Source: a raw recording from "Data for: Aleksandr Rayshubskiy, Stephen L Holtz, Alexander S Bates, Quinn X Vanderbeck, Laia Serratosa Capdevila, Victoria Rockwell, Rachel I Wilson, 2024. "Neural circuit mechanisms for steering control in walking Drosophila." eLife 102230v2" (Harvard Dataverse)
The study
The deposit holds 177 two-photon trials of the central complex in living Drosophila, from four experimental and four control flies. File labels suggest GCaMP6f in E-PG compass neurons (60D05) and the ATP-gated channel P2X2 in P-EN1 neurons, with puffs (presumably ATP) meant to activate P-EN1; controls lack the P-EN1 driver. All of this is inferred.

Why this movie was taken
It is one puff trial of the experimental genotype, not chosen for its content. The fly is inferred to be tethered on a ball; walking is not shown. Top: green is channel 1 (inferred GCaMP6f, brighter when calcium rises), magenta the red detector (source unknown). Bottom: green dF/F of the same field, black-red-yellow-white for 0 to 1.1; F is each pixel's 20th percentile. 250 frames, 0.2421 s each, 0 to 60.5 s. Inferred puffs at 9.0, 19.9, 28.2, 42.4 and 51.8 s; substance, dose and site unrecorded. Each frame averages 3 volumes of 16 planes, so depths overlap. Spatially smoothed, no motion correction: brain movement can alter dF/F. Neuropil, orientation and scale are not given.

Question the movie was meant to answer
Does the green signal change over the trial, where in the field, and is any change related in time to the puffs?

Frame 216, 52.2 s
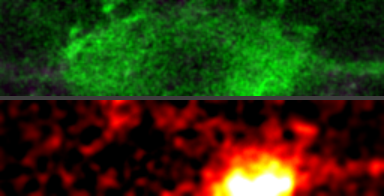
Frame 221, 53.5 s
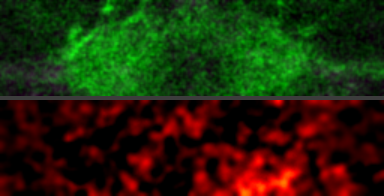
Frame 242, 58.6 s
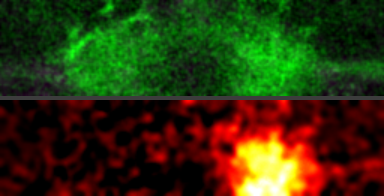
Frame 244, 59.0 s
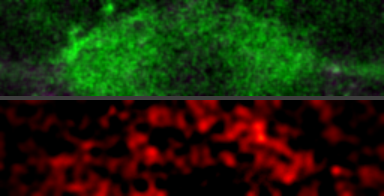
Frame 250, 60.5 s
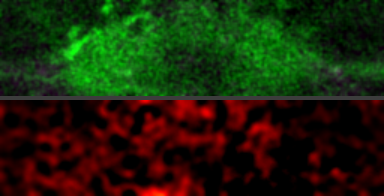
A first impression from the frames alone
Late on-off switching of the E-PG sector is nearly regular, with onsets about 1.4-1.5 s apart and no puff. After the fifth puff response the sector turns on and off abruptly. The notes place onsets at about 54.9 s (weak), 56.4, 57.8 and 59.3 s, so intervals are about 1.5, 1.4 and 1.5 s, with near silence between. The sheets show samples of this: weak at 55.2 s, strong at 56.9 and 58.6 s, quiet at 59.0 s. Noise or slow ATP clearance would not be expected to give such even spacing. The cause is a guess: a bump circling the ring and passing below the field each cycle (the fly spinning or walking in bouts), or alternation of recurrent excitation with delayed inhibition. Four onsets, one weak, could be regular by chance, and a faster rhythm could alias at 0.24 s sampling.

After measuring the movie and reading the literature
Compass flicker is real; regular beat not shown
Late in one recording part of a fly's brain compass brightens and dims two clear times with no logged puff, but these few events do not show a regular beat, and whether the signal moved out of view or faded cannot be seen.

What cannot be tested comes first. Walking, the rest of the ring and other trials of this fly are not available, so cause is inferred. The visible neighbouring sector also failed to light in either of the two dark gaps at issue (0 of 2), which counts against the simplest moving-bump account.

The flicker itself is genuine. After the fifth puff response the puff-responsive flank falls to its pre-puff level, brightens at 56.2-56.7 s, falls, brightens more at 57.9-58.4 s, and fades. These 2 clear events, with 1 weak one before, are many times the noise. In-plane motion explains 6% of the signal, and the red detector and opposite flank barely change; axial motion was not measured.

A regular beat is not shown. Three onsets, not four, survive ordinary thresholds, giving 2 intervals of 1.4-1.5 s; where the fourth counts, the third interval is 1.9 s. Random onsets are this regular in 6-12% of draws. There is no autocorrelation peak at 1.45 s. Power in that band gives p=0.11 or 0.058, depending on window, with 82% detection of an injected rhythm. Left free, the period is 1.8-1.9 s, p=0.20-0.40. In favour of a rhythm, the two clean intervals do agree and one window is near significance. But 0 of 5 other movies show this peak, and windows of similar power occur in the control (8.8%) about as in puffed trials (7.1 and 12.8%). One trial with no puff logged has a 3.4 s peak (p=0.002, uncorrected) that I did not pursue. The late excerpt is short, so a brief rhythm cannot be excluded.

The likeliest cause is still ordinary, at about 60%. The paper identifies the preparation: compass neurons imaged in the ellipsoid body, ATP puffed on P-EN1. It reports that the bump jumps after a puff, often returns, and often moves by itself. In 2 of 2 longer dark periods earlier in this movie the adjacent sector lights, so the bump does move within view. Because the field cuts off much of the ring, a bump crossing the lower edge would look like switching. That is inference for the late gaps, where in-place fading (about 28%) fits the visible pixels equally well; flank and mid sector are not simply opposed (r=0.01 overall). Related work shows the same moving bump following turns. I found no report of a 1.4 s compass rhythm, and this trial does not establish one. Whole-ring imaging with ball rotation would decide.

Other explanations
1. Irregular in-place fading and return of the bump (walking state, or excitation-inhibition balance): about 28%. For: nothing visible lights in the 2 gaps. Against: the unseen ring could hold the bump; no behaviour data.
2. True 1.4-1.5 s oscillation or circling at that period: about 5%. For: two matching intervals, band p=0.058 in one window. Against: no autocorrelation peak, 1.8-1.9 s when frequency is free, fourth event fails, 0 of 5 movies. A circling bump might be expected to cross the left flank, which stays below 0.1; but that flank responds weakly all through, so this is weak evidence.
3. Unlogged puffs or residual ATP: about 4%; the puff log itself is inferred, so not testable.
4. Imaging or processing: about 3%. In-plane motion explains 6%; purely axial movement was not measured. Mean of 3 volumes and summed depths cannot easily create swings of about 1 dF/F, but cropping the ring can make a moving bump look like switching. Per-pixel 20th-percentile F sets amplitude, not timing. The claimed regularity arises from a short excerpt and choice of events. Aliasing of a faster rhythm is not excluded, though averaging and GCaMP6f kinetics would weaken it (inference).

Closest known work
Nearest, opened in passages: PMC12279373, same data and manipulation; reports bump jump, return and spontaneous movement; does not mention regular switching in the passages found. What is left as new: nothing established; only the question of whether the bump fades between events.
PMC5440168 (opened, passages): E-PG bump moves round the ellipsoid body as tethered flies turn, driven by P-EN input; full ring, no ATP puffs.
PMC10881393 (opened, passages): EPG bump fairly stable in menotaxis, flies correct forced heading jumps; no such rhythm in the passages seen.
PMC10050492 (not opened, abstract): periodic bump attractors in a grid-cell model; different system. Green et al. 2019, cited by the source, was not found.

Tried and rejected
Autocorrelation with AR(2) surrogates, fixed-band and free-frequency spectra, onsets at five thresholds, hysteresis onsets (main-movie interval CV 0.47), random-onset simulations, injected-rhythm positive control, motion regression, red and left-flank references, gap-by-gap test of the mid sector. Limits: the late window is 24-30 frames, so a weak or brief rhythm cannot be excluded; the positive control missed 18%. ROIs in other movies were chosen by variance. fly23_24 events look like thin edge lines, typical of movement, so it is a poor negative. With the reader's stated intervals (1.5, 1.4, 1.5 s) chance regularity would be 0.7%, but 12% if equal within one frame and 12% for the intervals measured.

